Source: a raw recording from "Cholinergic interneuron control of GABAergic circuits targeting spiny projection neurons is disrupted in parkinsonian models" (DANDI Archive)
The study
The authors examine how striatal cholinergic interneurons, which release acetylcholine, influence GABAergic circuits that target spiny projection neurons, comparing healthy mice with mouse models of Parkinson's disease.

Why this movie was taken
It is one of many repeated trials collected to measure electrically evoked acetylcholine release in control and Parkinson's-model slices; it was not chosen for what it shows. It comes from a control male C57BL/6 mouse (mouse 2, slice 1, field 4, trial 3): striatum in a live 280 µm sagittal brain slice, two-photon imaging at 920 nm. GRAB-ACh3.0 is a membrane sensor that brightens when it binds extracellular acetylcholine. Left: fluorescence at fixed contrast. Right: dF/F against the 3 s before the pulse, from -20% (black) to +150% (white). The disc is 50 µm across; black corners and central dot are unscanned. The clip has 169 frames over 8.631 s (about 51 ms apart). A single electrical pulse is logged at 4.95 s, from a bipolar electrode outside the field. Any drug in the bath during this trial is not stated here. Frames are smoothed over three frames and in space, so fast or fine changes are blurred; flicker is photon noise, and motion and bleaching are uncorrected.

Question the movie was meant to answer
Does the sensor signal change around a single electrical pulse in control striatum, and if so when, where, by how much and for how long?

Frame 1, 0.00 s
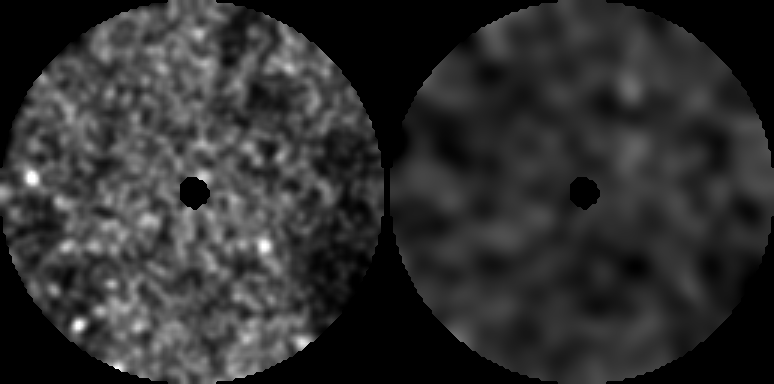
Striatal neuropil is at rest here, five seconds before the pulse. Cholinergic interneurons are only one or two percent of striatal neurons, but their axons branch so densely that release sites are thought to lie within micrometres of most membranes. Many fire spontaneously in slices, and the acetylcholine they release is thought to be short-lived and short-ranged, removed by diffusion and acetylcholinesterase (PMC8878708). It acts on muscarinic receptors on spiny projection neurons and other cells, and on nicotinic receptors on GABAergic interneurons and dopamine axons.

GRAB-ACh3.0, built on a muscarinic receptor, coats the membranes of expressing cells, so its fine-grained fluorescence probably marks a felt of dendrites, spines and axons too thin to resolve. The dim patches at one flank and near the upper edge are probably cell bodies or myelinated bundles with little sensor membrane. The few bright puncta could be sensor aggregates or autofluorescent granules.

The sensor sits about 9% above its later pre-pulse baseline on average across the disc, with mottling that photon noise can explain and no coherent hot spot. An offset shared by the whole field could be sensor that has not yet bleached or a little extra tonic acetylcholine; a relative measure cannot separate them. The single pulse will test how much acetylcholine local axons release together, and how long the sensor reports it.

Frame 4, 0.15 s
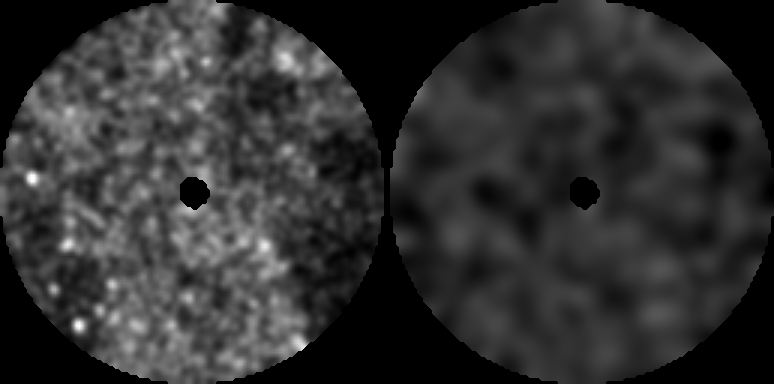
The striatal neuropil stays at rest over these 150 ms, and the sensor reports no change in acetylcholine that stands out from noise. Its average level stays 9-10% above the pre-pulse reference, while faint lighter and darker patches in dF/F shift from frame to frame without growing or spreading. Dips over the dim, sensor-poor flank come from few photons, which make the ratio least reliable, so they are poor evidence that acetylcholine fell there.

The quiet does not mean that cholinergic interneurons are silent. In slices they fire spontaneously at roughly 3-10 Hz (PMC8878708), so some axons crossing this field could well have fired in this time. Unsynchronised release from scattered sites, quickly removed by diffusion and acetylcholinesterase, would probably be too small and local to survive the smoothing. The bright puncta hold their place while flickering in brightness, as small objects sampled with few photons would, and they show that the tissue is not drifting noticeably.

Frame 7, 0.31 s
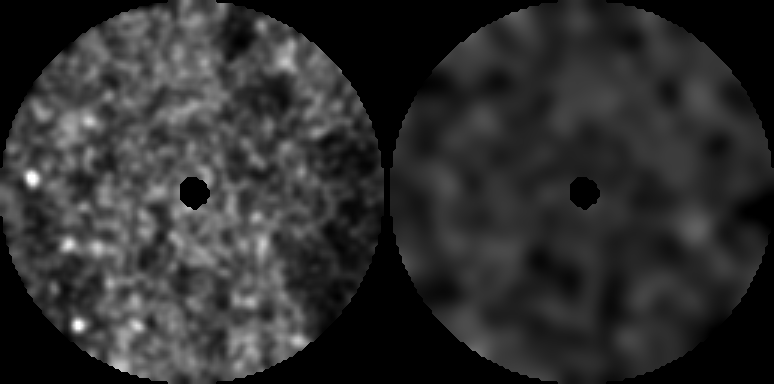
The striatal neuropil is still at rest, and the sensor gives no sign of a coordinated rise in acetylcholine: its average level eases slightly, to about 8% above the reference. One small patch beside the sensor-poor flank looks slightly brighter in dF/F over the last two or three frames. It is only a few micrometres wide, no stronger than a modest fluctuation, and it lies where low fluorescence makes the ratio noisy. The three-frame smoothing would also stretch a chance burst of photons over about this long.

A spontaneous release event from a cholinergic axon is possible in principle, since a receptor-based sensor may hold its ligand after the free transmitter has gone. A real event might then fade gradually in place, or recur at the same site, whereas noise should simply wander off. For now noise is the simpler reading, and it sets the size that a pulse-evoked signal must exceed.

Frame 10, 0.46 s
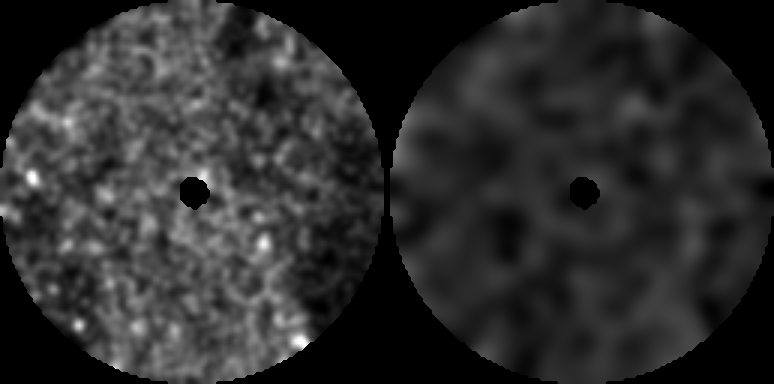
The striatal neuropil remains at rest, and the sensor shows no coordinated acetylcholine rise; its average level slips from about 8% to 6% above the reference. The small patch beside the sensor-poor flank weakened within about 50 ms and had largely merged into the surrounding mottling by 100 ms, leaving only a faint, differently shaped streak nearby. That is about as long as the three-frame smoothing would stretch a chance burst of photons, so noise is now the better reading, although a very brief release event cannot be excluded on duration alone.

Among the bright puncta, which keep their positions, one dims here while another, nearer the sensor-poor flank, brightens. Photon noise or a slight focus shift could do this, and neither punctum is matched by a spreading dF/F signal, as release into the surrounding neuropil would probably produce. Any spontaneous cholinergic firing therefore stays below what this trial can resolve.

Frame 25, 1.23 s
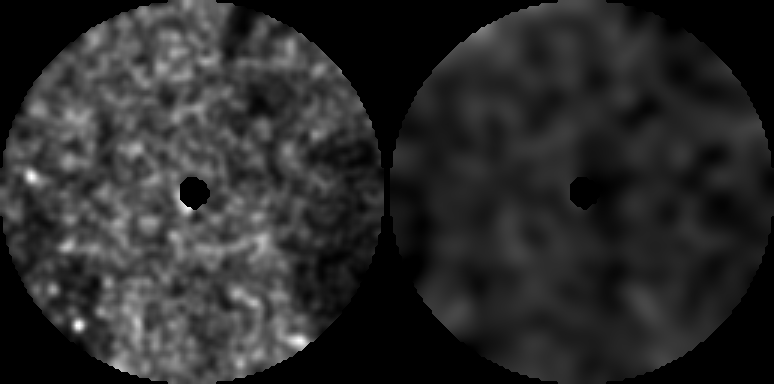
The striatal neuropil stays at rest through the first 1.2 s, with no coordinated acetylcholine rise. The sensor instead loses fluorescence across the field: average dF/F falls from about 9% to 3-4% above the reference, in sensor-rich tissue and sensor-poor flank alike, with no sign that the tissue moved. Early bleaching of a vulnerable fraction of the sensor is the likeliest cause, and similar early losses of varying size occur in other control slices from this study; a fall in tonic acetylcholine is possible but nothing here reports it.

A faint patch over the sensor-poor flank appears at about 0.98 s and a differently shaped one lies nearby at 1.13 s, but neither persists to 1.23 s. With so little sensor membrane there, photon noise remains the simplest explanation.

One small punctum beside that flank fades after 0.46 s, brightens in the same place near 1.13 s, then dims again. Reappearance at one site might hint at repeated release, but no clear dF/F halo spreads into the neighbouring neuropil, although smoothing could dilute a very local signal. A granule or sensor aggregate sampled with few photons is at least as likely. Unsynchronised cholinergic firing may continue unseen.

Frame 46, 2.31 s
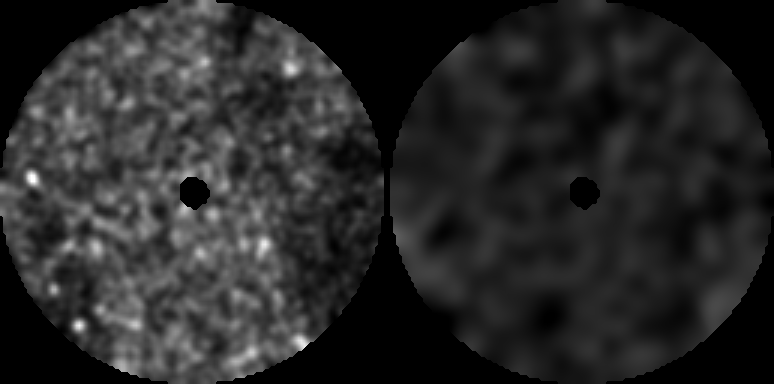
The striatal neuropil stays at rest to 2.31 s, with no coordinated acetylcholine rise. A small patch close to the unscanned centre brightens modestly in dF/F at 1.44 s, is weaker at 1.59 s and has gone by 1.75 s. One brief local release event followed by sensor unbinding could look like this, but so could chance photons, since the patch is no stronger than earlier fluctuations and does not return.

A punctum at the edge of the sensor-poor flank is visible from 1.44 s to 2.31 s, brightest near 1.75 s, without a matching dF/F patch. That favours a fixed granule or aggregate over a release site.

The sensor's average level keeps easing down, from about 3.5% above the reference at 1.23 s to about 1% at 2.31 s, more slowly than in the first second. A fast loss that slows is what partial bleaching would give, so this decline is weak evidence about tonic acetylcholine. From 1.95 s the tissue is inside the 3 s reference window, so dF/F there must average near zero by construction.

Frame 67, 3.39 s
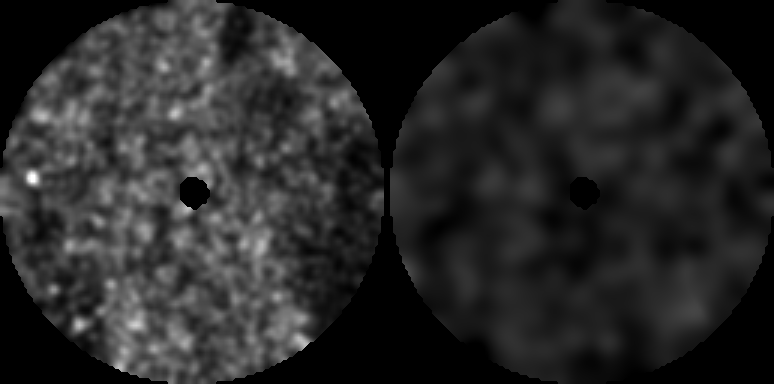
The striatal neuropil is still at rest at 3.39 s, 1.5 s before the pulse, and the sensor shows no coordinated acetylcholine rise. The strongest dF/F patch, about 2.47 s at the field edge opposite the sensor-poor flank, is gone by 2.67 s. It lies beside a small dim hollow with little sensor, and it lasts only about as long as the smoothing would stretch a chance burst of photons, so noise is the better reading.

The punctum at the margin of the sensor-poor flank is bright at 2.47, 2.67 and 3.19 s but weak at 3.03 and 3.39 s, still with no clear dF/F halo. This again suits a fixed granule or sensor aggregate better than a release site.

The sensor's average level stays within about 1-2% over this second, so any tonic acetylcholine appears steady at this resolution. Cholinergic axons may still be firing out of step, each releasing too little to detect, whereas the pulse could recruit many together.

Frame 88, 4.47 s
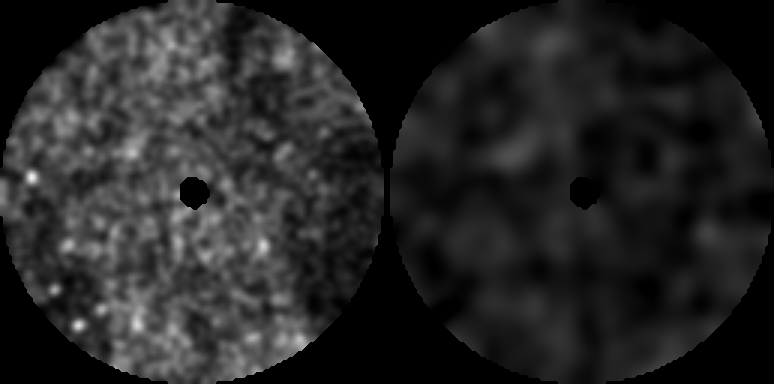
The striatal neuropil is still at rest at 4.47 s, about half a second before the pulse, with no coordinated acetylcholine rise. The sensor's average level drifts down slowly, from about 0.5% above the reference at 3.39 s to about 2% below it now. This shallow fall continues the earlier decline and is probably bleaching, though a small drop in tonic acetylcholine would look the same. It also means that the level just before the pulse, rather than zero, is the fairer mark against which to judge a response or an undershoot.

A curved patch over the sensor-poor flank at 4.32 s has shrunk to a smaller spot nearby by 4.47 s, as photon noise in low-sensor tissue would do. A new patch at 4.47 s is a little more interesting because it lies in sensor-rich neuropil and coincides with slightly brighter fluorescence. A small spontaneous release is possible, but the patch is no stronger than earlier fluctuations. If it is real, it might linger in place over the next few frames rather than vanish as quickly as the smoothing allows.

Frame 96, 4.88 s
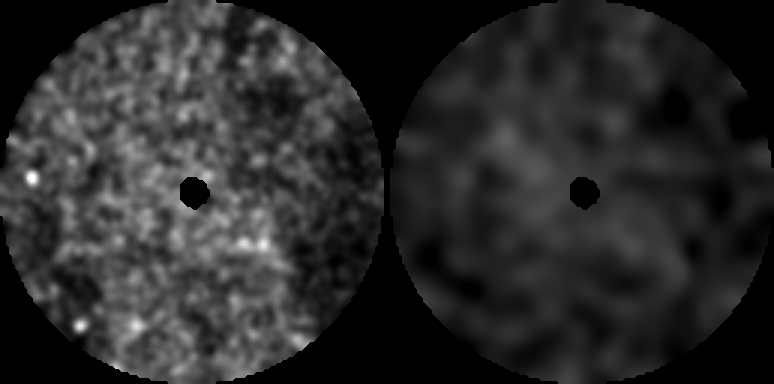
The striatal neuropil stays near rest until about 4.83 s. At 4.88 s the sensor brightens faintly over much of the sensor-rich tissue around the unscanned centre, more broadly than the earlier mottling, while the outer field and the sensor-poor flank stay at their resting level. This label precedes the logged pulse at 4.95 s, but three-frame smoothing can mix in the next frame, whose scan probably spans the pulse. The faint rise may therefore be the first trace of evoked acetylcholine, carried backward in time, rather than release before the stimulus. Coordinated spontaneous firing or chance noise remains possible, and the coming frames should decide.

The patch in sensor-rich neuropil at 4.47 s halved by 4.52 s and was lost by about 4.57 s. That is how the smoothing spreads a fluctuation confined to a single frame, so noise is the better reading. Brightness near that site at 4.88 s belongs to the wider lift and follows a gap, so it does not revive the case for a release event there.

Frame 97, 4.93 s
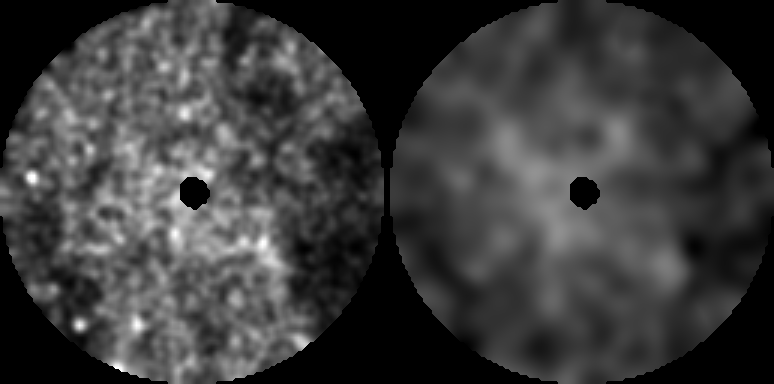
Cholinergic axons have very probably begun to release acetylcholine together. The sensor's lift strengthens and widens across the neuropil within one frame, to about 50% dF/F within 8 µm of the field centre and about 35% in the next few micrometres, with raw fluorescence also brighter there. Unlike earlier mottling, it joins across tens of micrometres. The pulse probably triggers axonal spikes and calcium-driven vesicle release from many varicosities at once, too fast for acetylcholinesterase to prevent sensor binding.

The label still precedes the logged pulse by about 20 ms, but the scan and three-frame smoothing can include what follows it. The growth supports reading the 4.88 s lift as this response carried backward, so true onset and rise speed cannot be read here.

The response is uneven: the outermost neuropil reaches only about 12%, and the sensor-poor flank has barely moved. Since the gradient is centred on the field itself, it may reflect when each part of a frame was scanned as much as where acetylcholine was released. The patches may reflect denser release sites, but noise and shared raw frames could also make them recur in place.

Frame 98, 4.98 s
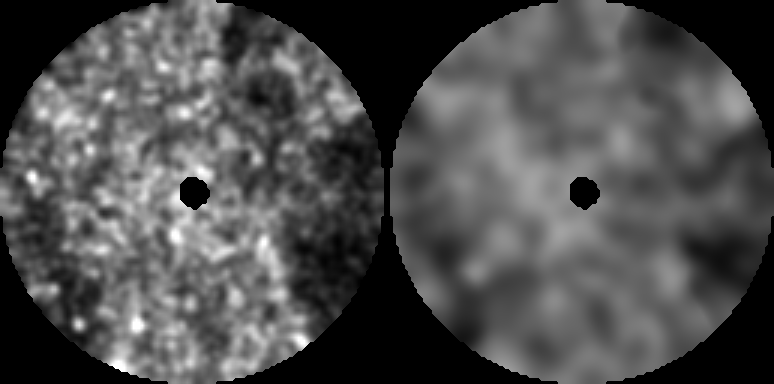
Acetylcholine released by the pulse now reaches sensor across nearly the whole field. dF/F climbs to roughly 30-70% in sensor-rich neuropil, about 50% on average, and raw fluorescence brightens too. This is the first frame labelled after the pulse, so evoked release is now the firm reading. Many cholinergic varicosities probably released together, their acetylcholine overlapping before acetylcholinesterase could clear it.

The rim has risen strongly, including a bright patch above the sensor-poor flank, but still lags: about 37% on average against about 60% near the centre. I would not call this a spreading wave. A spiral scan, which the unscanned centre suggests, could visit the rim before the pulse and the centre after it within one frame, and other control slices from this study show the same centre-first order.

Parts of the sensor-poor flank look close to baseline, yet raw fluorescence there has risen by about a quarter, so the sensor it contains does respond; the dF/F display damps dim tissue. Its smaller response may reflect fewer release sites, or unresponsive background light diluting the ratio in a cell body or myelinated bundle.

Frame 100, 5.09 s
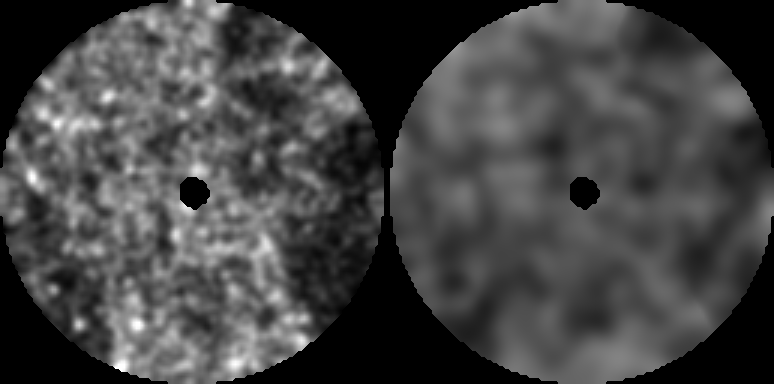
The evoked acetylcholine signal peaks and turns over. Averaged across the field, the sensor holds its maximum from 4.98 to 5.03 s, at about 44-45% dF/F, then drops to about 32% by 5.09 s, with raw fluorescence falling too while the puncta hold position. Acetylcholine is probably now being removed faster than axons release it, by diffusion and acetylcholinesterase, and the remaining signal partly reflects sensor still bound.

The centre turns first: it falls from about 61% to 46% by 5.03 s and 32% by 5.09 s, while the rim is still climbing, to about 44%, at 5.03 s. By then the field is close to even. A pulse arriving mid-scan could explain both orders, if the rim is visited before the pulse in the first responding frame and so is caught at an earlier stage of the response in each later one. Local differences in release or clearance remain possible.

The field loses about a quarter of its signal within one frame, so the sensor must release its ligand fast enough to follow.

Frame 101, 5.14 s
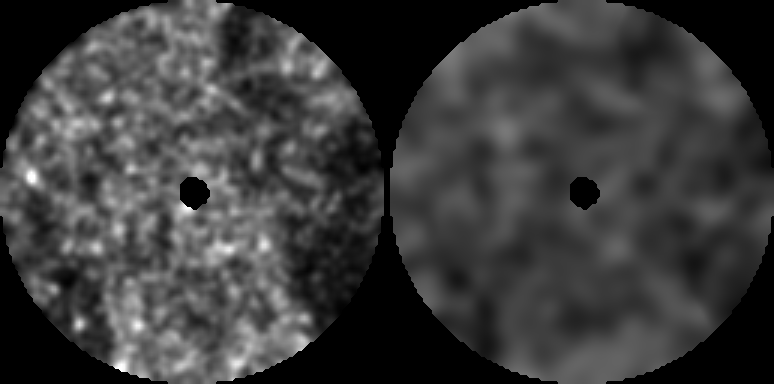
Acetylcholine clearance probably continues to outpace release, and the sensor response keeps falling across most of the neuropil without a second rise. Much of the sensor-rich tissue is now at very roughly 15-40% dF/F, about 25% on average, still above its pre-pulse level. Free transmitter near release sites may already be gone, so the remaining signal may be partly GRAB-ACh3.0 letting go of its ligand. Clearance still matters, however: in other striatal slices a drug that inhibits acetylcholinesterase prolonged this sensor's signal after a single pulse (PMC13449880).

The rim now dims too, including the patch above the sensor-poor flank, which fits the idea that each frame samples the rim slightly earlier in the response than the centre. The rim opposite the upper edge stays brighter, so local differences in release or clearance remain possible.

The fine pattern is a poor map of release sites: a dark spot near the centre at 5.09 s has filled in, while a bright area nearby has shrunk to a small spot. Photon noise could produce both over a broadly shared decay.

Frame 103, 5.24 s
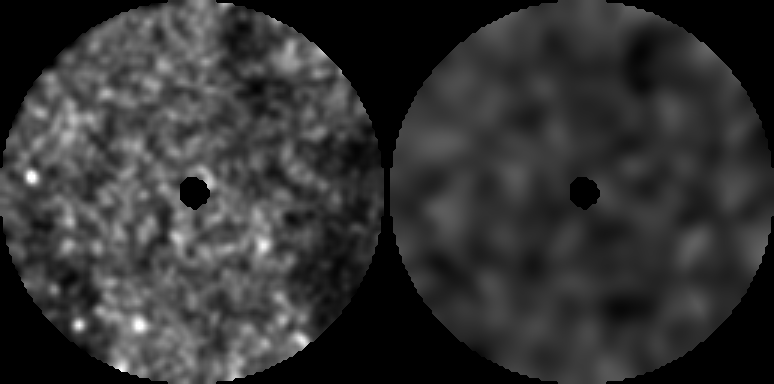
Acetylcholine release evoked by the pulse is probably over, and the sensor is nearing its resting state about 0.3 s after it. Most sensor-rich neuropil falls from very roughly 15-30% dF/F at 5.14 s to 5-20% at 5.24 s, with raw fluorescence also dimmer. The absence of a second rise argues against strong, prolonged release across the field. In other slice work, muscarinic autoreceptors curb release and cholinergic interneurons often pause after synchronous activation; either could help here, but clearance plus sensor unbinding is enough to explain the decay.

The rim opposite the upper edge, which stayed brighter at 5.14 s, has now dimmed too, weakening the case for slower clearance there. Small patches persist or brighten over the sensor-poor flank, while the dim area near the upper edge reads close to or below baseline. With so few photons in both, noise is likelier than lingering or depleted acetylcholine.

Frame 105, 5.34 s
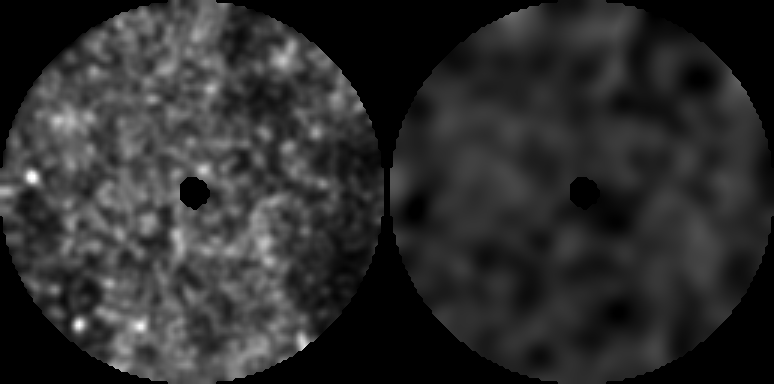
Striatal neuropil has nearly finished its response to the pulse, and the sensor is settling close to its resting state about 0.4 s afterwards. The residual signal slips from very roughly 5-20% dF/F to about 0-10% across most sensor-rich tissue. This is a smaller step than the drop just after the peak, as expected if acetylcholinesterase has already removed most free transmitter and the last ligand-bound GRAB-ACh3.0 is unbinding.

Several small spots now read below baseline, including one beside the unscanned centre and others near the rim. A pause in tonic cholinergic firing could lower the sensor signal, but it should do so broadly, and these spots are scattered among tissue still at or slightly above zero, so noise is likelier. An elongated patch at the margin of the sensor-poor flank has softened and spread rather than stayed bright, giving no good evidence of lingering local release. The coming second should show whether a field-wide undershoot develops.

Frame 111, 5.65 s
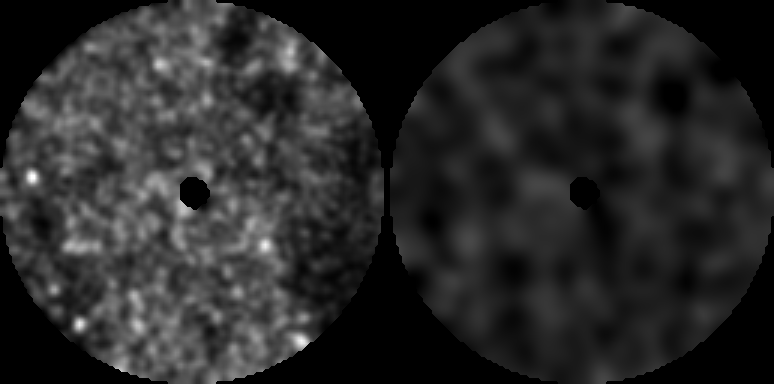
Striatal neuropil is close to its pre-pulse state by roughly 0.5 to 0.7 s after stimulation, but not quite there. The broad dF/F seen at 5.34 s fades to about 2% and then levels off, with no second rise. Because the tissue sat about 1.5% below the reference just before the pulse, this leaves a faint remnant of roughly 3% across the field. The last ligand-bound GRAB-ACh3.0 letting go could explain it, as could a little lingering or resumed release; the signal is too small to tell them apart.

No field-wide undershoot has developed so far. A cholinergic pause would lower the signal only if tonic acetylcholine had been occupying enough sensor beforehand, so a pause could still pass unseen. The dark spot beside the unscanned centre at 5.34 s fills in by about 5.50 s, and a differently shaped dark streak appears nearby at 5.65 s, as noise would do and lasting local depletion would not.

The punctum at the margin of the sensor-poor flank is bright again around 5.55-5.65 s without a dF/F halo, which supports a fixed granule or aggregate rather than renewed release.

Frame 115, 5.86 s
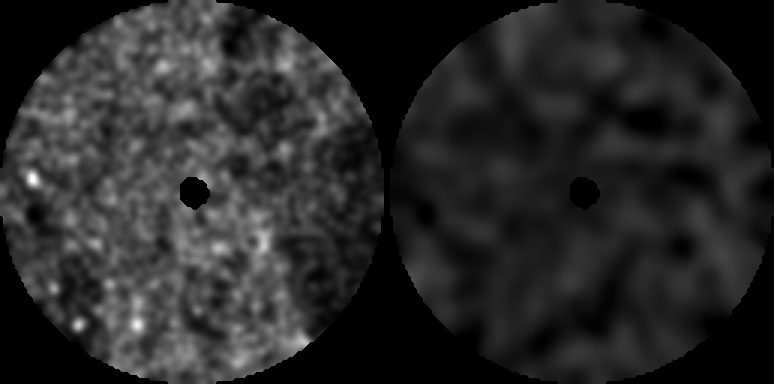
The striatal neuropil is settling over about 0.7 to 0.9 s after the pulse, with neither a second acetylcholine rise nor a field-wide undershoot. The average sensor level, about 1%, remains some 2-3% above where it sat just before the pulse, so the faint end of the evoked response, or a slight change in tonic release, may still be present beneath mottling that continues to rearrange. Resumed tonic firing or a lingering cholinergic pause could otherwise pass unseen, because either may change sensor occupancy too little to measure here.

The most persistent dip, from 5.75 to 5.86 s, lies beside the dim hollow near the upper edge, changing shape from frame to frame. Few photons over a sensor-poor cell body or bundle explain it better than local loss of acetylcholine. A rounder dip between the centre and the sensor-poor flank appears at 5.75 s and is largely gone by 5.86 s, as noise would be.

The punctum at the flank margin has faded again since 5.70 s, while another far from it brightens, neither with a distinct dF/F halo that would suggest release.

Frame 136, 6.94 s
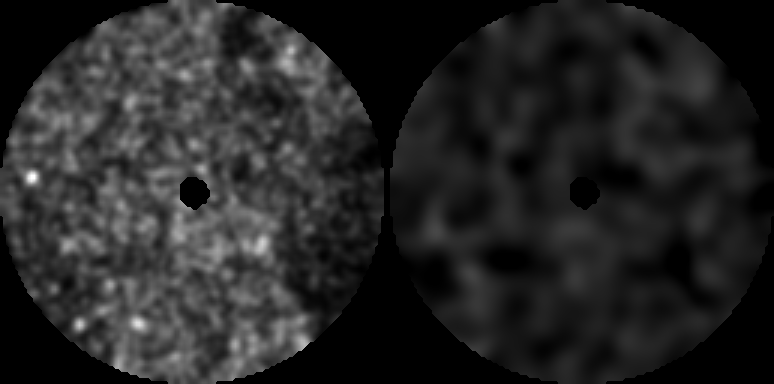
The striatal neuropil completes its return to rest at about 1 s after the pulse, with no second acetylcholine rise through 2 s. The faint field-wide remnant disappears between 5.86 and about 6.0 s, when the sensor reaches the level it held just before the pulse. The evoked release therefore looks like one brief, shared event, without delayed release or rebound firing synchronised enough to detect.

The average level then lies about 1-2% below zero, dipping briefly to about -3.5% near 6.5-6.6 s. That is where the slow pre-pulse decline had already taken it, so this is not a clear undershoot; bleaching is the simplest reason the trace sits below its reference.

The lower part of the sensor-poor flank brightens at 6.37 and 6.58 s, then largely loses that patch by 6.78 s. A separate patch beside the unscanned centre at 6.78 s is gone by 6.94 s. Small spontaneous releases are possible, but neither patch exceeds the pre-pulse mottling, so noise remains likelier. The dip near the upper-edge hollow has not lasted either, which weakens the case for local acetylcholine depletion there.

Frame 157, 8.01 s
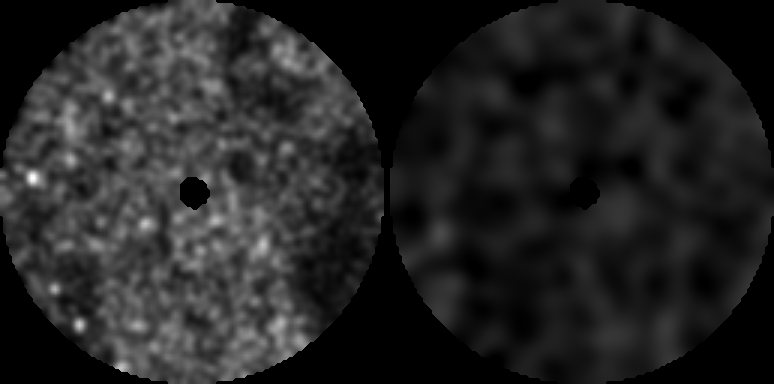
The striatal neuropil stays at rest from about 2 to 3 s after the pulse, with no second acetylcholine rise and no sustained undershoot. The sensor's average level holds at about 1.5-2% below zero, the same as just before the pulse, and is lower only briefly, at about -3.5% near 8.01 s. That argues against a long pause in tonic release deep enough to detect, although modest bleaching or a small change in sensor occupancy could hide within it.

The strongest dips, over the sensor-poor flank at 7.09 s, have largely filled in by 7.30 s, and others appear there later in different shapes, as few photons would produce. A small dip beside the unscanned centre at 6.94 s is lost by 7.09 s, and others recur nearby at 7.60 and 8.01 s, so lasting local depletion is unlikely. Cholinergic axons may again be firing out of step, each release too small to resolve.

